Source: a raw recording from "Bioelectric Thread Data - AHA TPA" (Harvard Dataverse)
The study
Fibrin threads seeded with human iPSC-derived cardiomyocytes (WTC-GCaMP6f line) are meant to carry excitation between pieces of heart tissue. Optical mapping was repeated on one preparation, a thread (crossbar) bridging two linear engineered heart tissues (upright bars), on day 2 of coupling. Trials are not independent samples.

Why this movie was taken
The mould was rotated so that the tissue not paced in earlier trials is stimulated; it is inferred, not confirmed, to be at left. Left panel: raw fluorescence, grey (voltage dye di-4-ANEPPS, per the data dictionary). Right panel: the same field as -dF/F, 0-5%, black-purple-orange-pale yellow; bright = depolarised. The trigger recorded 8 pulses, at 0.29 s and then every 1.000 s; a pulse does not imply a response. 409 frames of 20 ms, each averaged from 1 ms frames, cover the whole recording, 0-8.18 s. Change is against a 2 s running baseline, lightly smoothed and damped in dim areas. Motion is uncorrected: edge flicker or texture may be movement, and glow beside tissue may be scattered light. Use of a contraction blocker is not recorded; pixel size is unknown.

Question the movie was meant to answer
When this other tissue is stimulated, where and when does signal change in each tissue and the thread, and how does it relate to the pulses?

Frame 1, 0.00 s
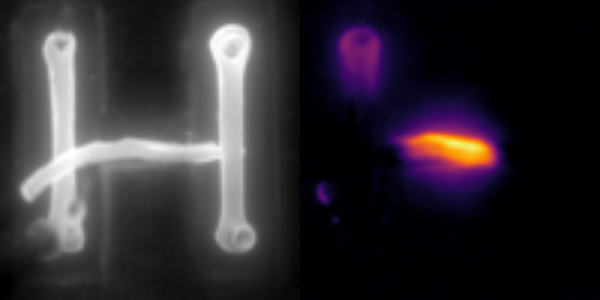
This preparation is a small cardiac circuit: two engineered tissue bars joined by a fibrin thread whose fibres carry human iPSC-derived cardiomyocytes. In such cells, sodium and calcium currents depolarise the membrane and gap junctions pass the current on to neighbours, so a thread can act as a cable only if its cardiomyocytes connect along its length and couple to the tissue at both ends. After two days of contact, the experiment stimulates what is probably the left tissue and asks whether excitation crosses its junction with the thread, travels along it, and enters the right tissue.

The thread is already active before the first recorded pulse at 0.29 s. Its cardiomyocytes are strongly depolarised from mid-span toward the right tissue, but the signal ends short of that junction, and the right tissue shows no change. The upper end of the left tissue is weakly depolarised, while its middle, where the thread crosses, is dark. This activity could be spontaneous, as is common in immature iPSC-derived cardiomyocytes, or the tail of a response to stimulation before recording began. One frame cannot give direction, or tell whether the two active regions belong to one wave. The glow around the thread is probably scattered light.

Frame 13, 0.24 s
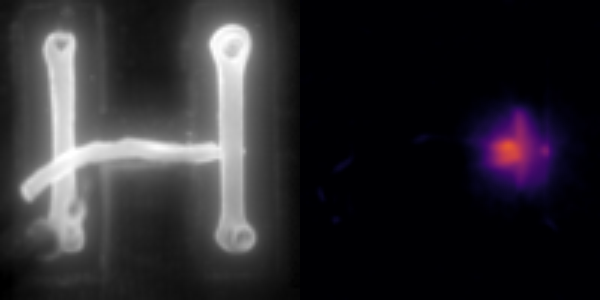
Excitation is travelling along the thread toward the right tissue and has probably just begun to enter it, all before the 0.29 s pulse, so that pulse cannot have started it. The thread's cardiomyocytes repolarise in sequence from mid-span toward the right, while the leading edge of depolarisation advances to the junction by about 0.08 s. The earlier gap before the junction was therefore a wavefront still on its way, not a block. The upper end of the left tissue also repolarises, by about 0.16 s, which fits an earlier left-to-right beat but does not prove it.

At the junction the front seems to hesitate for roughly 0.05-0.1 s, although glow from the thread hides the contact itself. Signal then appears in the right tissue along its thread-facing edge, reaching up and down by 0.24 s. A thin thread driving a larger tissue must supply current to many resting cells, which could explain the delay. A small nub on the tissue's far side, level with the thread, depolarises abruptly at about 0.17 s, before the far-side tissue around it, so it is probably the thread's own tip passing under or through the tissue. Because the new signal follows an edge, movement or scattered light could contribute; further spread along the tissue would confirm capture.

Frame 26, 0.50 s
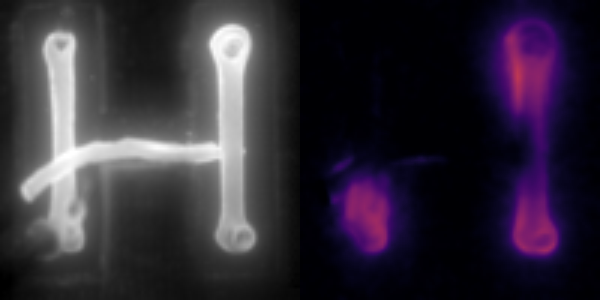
The right tissue is captured. Excitation spreads from the thread junction toward both ends, reaching the lower end by about 0.42 s and the upper end by 0.46-0.50 s. This ordered spread rules out scattered light or edge movement as the main source. The upward front is slanted, leading on the thread-facing side, as expected if the thread delivers current there. Cardiomyocytes beside the junction repolarise first, from about 0.36 s, and by 0.50 s the middle has faded while both ends remain depolarised.

A separate wave begins in the left tissue after the 0.29 s pulse. Its lower end shows faint signal at 0.36 s, then depolarises clearly by 0.42 s, and activity extends up to just below the thread crossing by 0.50 s. The timing fits a paced response from the lower end, though one beat cannot exclude coincidence. The thread itself has not re-excited; its faint, nearly stationary edge streaks are probably movement. The right tissue is therefore still finishing the earlier beat while the left starts another.

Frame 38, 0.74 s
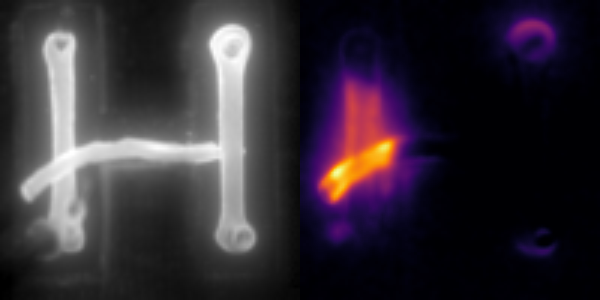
Excitation in the left tissue has passed the thread crossing and split, continuing up the tissue and entering the thread. Its front reaches the thread's lower edge by about 0.5 s and disappears behind it; cardiomyocytes just above then depolarise by 0.58-0.62 s. Across this hidden stretch the wave averages about three-quarters of its speed farther up, so the tissue probably conducts beneath the thread with little delay. The upward wave is approaching the upper end by 0.74 s while the lower end repolarises.

The thread follows its host. It depolarises along its upper edge at the crossing by 0.66 s, across its width by 0.70 s, and by 0.74 s toward both its free end and the right tissue. This order supports tissue-to-thread transfer, probably through new gap junctions. Its stronger signal need not mean a larger voltage change.

The faint streak at the left crossing was there before this wave and the mid-span streak stays put, so both are probably movement; true excitation of the thread starts only after the tissue above the crossing fires. The right tissue finishes repolarising at its ends, which activated last, so it should be recovering before this wave arrives.

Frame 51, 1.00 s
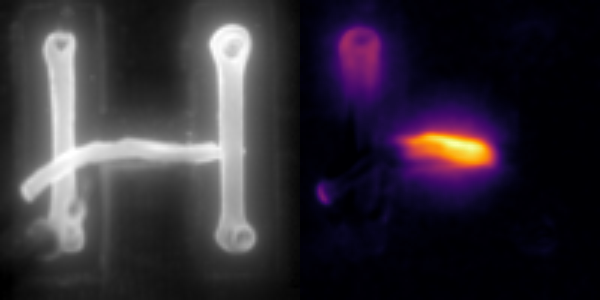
The thread is carrying the left tissue's excitation toward the right tissue. Its wavefront advances at a fairly steady pace from just beyond the left crossing to just short of the right junction. Steady advance suggests that gap-junction coupling among the thread's cardiomyocytes is continuous enough for each group to excite the next. Repolarisation follows behind, fading at the crossing by about 0.92 s, so a travelling band of depolarised cells remains. The branch into the thread's free end has nowhere to go and dies out, its tip fading last.

The left tissue's upward wave reaches its upper end by 0.88 s, then repolarises from the crossing upward. The right tissue loses its last signal by about 0.92 s and is quiet, probably excitable again, though not yet captured by this beat.

This state closely matches 0.00 s, one pacing interval earlier. That strengthens the case that the first beat was driven from the left by stimulation before recording, rather than arising spontaneously in the thread.

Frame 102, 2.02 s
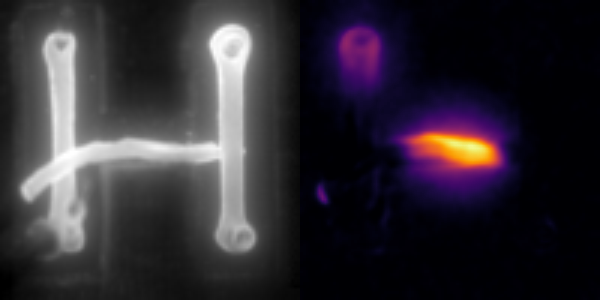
The circuit has completed one full relay and begun the next. The beat that followed the 0.29 s pulse reaches the thread's right end by about 1.08 s, and by 1.34 s the right tissue is depolarised well above and below the junction. Its ends are active at 1.52 s while its middle has mostly repolarised. Right-tissue capture thus starts about 0.85-0.9 s after the pulse and reaches the ends only after 1.1-1.25 s, so activity there around the 1.29 s pulse belongs to the previous one. The tissue's far side activates about 0.1 s after its thread-facing edge, a slow crossing that fits cardiomyocytes aligned along the bar.

After that pulse, the left tissue starts again from its lower end, at about 1.41 s, passes the crossing by 1.68 s and drives the thread by 1.74 s. The thread is quiet in between, which argues against the right tissue re-exciting the left through it. By 2.02 s the thread's wave is back near its 1.00 s position, slightly farther along.

This repeat supports 1:1 pacing and makes coincidence less likely, although an intrinsic rhythm near 1 Hz remains possible. Gap-junction coupling apparently recovers the same route and timing each beat.

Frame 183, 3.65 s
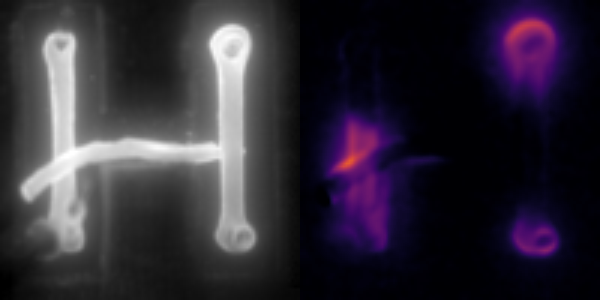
The circuit holds stable 1:1 conduction: each beat from the left tissue crosses the thread and captures the right, with no visible dropped beat or alternation. At 3.65 s, 0.36 s after the pulse, depolarisation has again just passed the left crossing while both right-tissue ends remain active, closely matching 2.65 s. With so little drift over several pulses, a free-running rhythm would have to match the pacing interval almost exactly, so the stimulus very probably sets the rate.

The 2.29 s beat leaves the crossing by 2.77 s and reaches the right junction by about 3.1 s. Thread cardiomyocytes conduct a little slower than the left tissue and a little faster than the right, so they probably form an electrically continuous strand. By 3.27 s the right tissue is active only around the junction; most of its length follows by 3.41 s. The repeated short hesitation at the junction, under about 0.1 s, fits a current-load mismatch, with thin thread driving larger tissue. Right capture starts before the 3.29 s pulse, so that pulse cannot have caused it.

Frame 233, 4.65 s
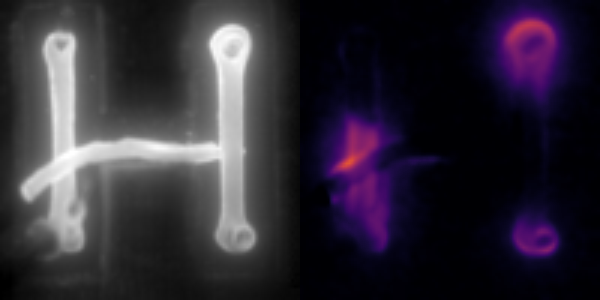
The circuit relays another full beat with no visible change in route or timing. At 4.65 s, 0.36 s after the latest pulse, the left tissue's front has again just passed the crossing while both right-tissue ends remain active, matching 3.65 s.

This cycle shows how the relay stays one-way. The thread's right end is depolarised from about 4.08 to 4.32 s, and the right tissue beside it is captured from about 4.15-4.2 s, so the thread's last cardiomyocytes are still depolarised when their neighbours fire. The tissue's wave then spreads to its ends by 4.49 s without re-exciting the thread. The thread is probably still refractory, with sodium channels not yet recovered, so the late-captured tissue cannot send an echo back.

Each region is depolarised for only a few tenths of a second, although baseline subtraction may shorten this. The long rest before the next wave probably allows ion channels to recover, supporting stable 1:1 conduction even though the whole journey takes longer than one pacing interval.

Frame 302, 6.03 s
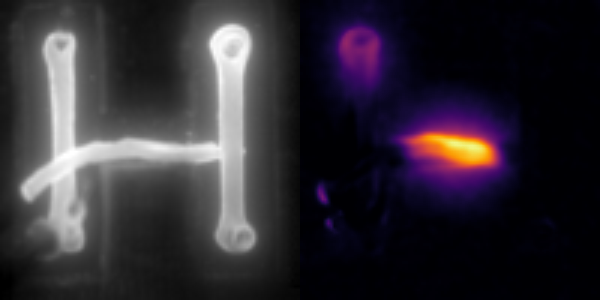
The circuit keeps relaying every beat along the same route, with no sign of fatigue or block. At 6.03 s, 0.74 s after the latest pulse, the thread's cardiomyocytes carry the wave toward the right tissue while the left tissue's upper end repolarises, almost exactly as at 5.03 s. The front has moved steadily along the thread since 5.77 s, so gap-junction coupling and sodium-channel recovery are probably keeping pace with the 1 s interval.

Faint streaks at the left crossing and mid-span return from about 5.15-5.29 s, before the left tissue's new wave arrives, so they are not excitation. The thread beside the crossing shifts slightly with each beat and settles back over the following 0.4 s or so; the streaks strengthen as it settles, so they probably mark the thread returning to its resting position after its own or the left tissue's contraction. They coincide with right-tissue depolarisation, but a pull from that tissue is not needed to explain them. True excitation at the crossing becomes clear only by 5.65 s and fills the thread there by 5.77 s.

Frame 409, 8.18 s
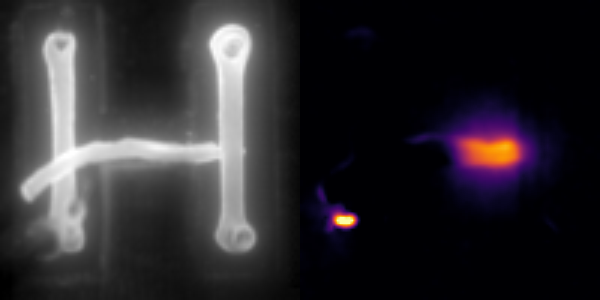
The circuit delivers its last recorded pulse along the same route, and the recording ends just before the right tissue would be captured. After the 7.29 s pulse, the left tissue depolarises from its lower end, faintly at 7.42 s and clearly by 7.56 s, then excites the thread across the crossing by 7.80 s. The wave stands at the right junction at 8.18 s, matching 7.18 s. The right tissue's activity at 7.30-7.56 s therefore belongs to the preceding beat, about one second after its pulse.

A loose fragment beside the left tissue's lower end lost about a tenth of its fluorescence within 0.1 s at about 6.6 s, while that end was depolarised, and stays dim through rest and excitation. The intense spot there is therefore not an action potential; contraction may have shifted the fragment.

Overall, the left tissue drives the right through the thread's cardiomyocytes, most simply explained by gap-junction coupling at both junctions. One steady rate cannot show how fast this relay can run, or whether it works in reverse.

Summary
In this recording the preparation works as a one-way relay: left tissue, thread, then right tissue. Each beat starts at the left tissue's lower end, at about 0.41 s in the first cycle, just after the 0.29 s pulse. Excitation passes the crossing at about 0.58-0.62 s, then splits. One branch climbs to the upper end by 0.88 s; the other enters the thread at 0.66-0.70 s, running into its free end and toward the right tissue. The thread's cardiomyocytes carry it steadily to the right junction by about 1.08 s, at close to the speed of the tissues themselves. After a short hesitation, the right tissue depolarises outward from the junction, and its ends are active at 1.52 s while its middle recovers. Gap junctions along the thread and at both contacts are the simplest explanation, though not shown directly. The cycle repeats every second with no visible dropped beat. The right thread segment activates nine times in the kymograph; the first activation, at 0.00 s, precedes all recorded pulses. Recording ends at 8.18 s with the last wave at the right junction.

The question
The movie answers where and when clearly, and the relation to the pulses well. The left tissue responds about 0.1 s after a pulse, the thread near its crossing at about 0.4 s, its right end at about 0.8 s, the right tissue beside the junction at about 0.85-0.95 s and its ends at 1.1-1.25 s. Right-tissue activity around each pulse therefore belongs to the preceding one, as at 0.50 and 4.65 s. Seven pulses are followed by right-tissue capture; the eighth reaches the junction, but capture falls after the recording. The left tissue's delay after the pulse stays constant within about 0.02 s over eight pulses, which strongly suggests pacing control. Other trials make a matching intrinsic rhythm unlikely: unpaced beats were irregular, and in trial 053, under the same 1 Hz pulses, the left tissue's delay drifted and one pulse had no response. Electrode position remains inferred.

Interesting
First, excitation hesitates for roughly 0.05-0.1 s at the right junction, then spreads. The thin thread may struggle to charge a larger tissue, or coupling there may be immature. In other iPSC-cardiomyocyte sheets a narrow-to-wide step delays or blocks conduction, mainly at rates well above 1 Hz (PMC6610482). I am moderately sure of the delay, less of its cause, because glow from the thread hides the contact. Analyse the 1 ms frames, vary thread width, and partly block gap junctions.

Second, the right tissue's wave never visibly re-excites the thread. Refractoriness is the likely reason: the thread's last cells are still depolarised when the tissue is captured. A fixed one-way block is unlikely, because in a trial before the mould was rotated (046) the tissue now at right was paced and drove the thread the other way, though at 1.5 Hz only every second beat got through. In this direction at 1.5 Hz (057) the left tissue followed every pulse and the thread missed one, so entry into the thread may be the weak link. Add premature stimuli to each tissue to find the limit.

Third, faint streaks on the thread, at the left crossing and mid-span, appear before each new wave reaches it. They overlap with right-tissue depolarisation, but the mid-span streak also grew during a pause in trial 053 when that tissue was at rest. They more likely show the thread settling back after its own or the left tissue's contraction. Repeat with a contraction blocker and motion tracking.

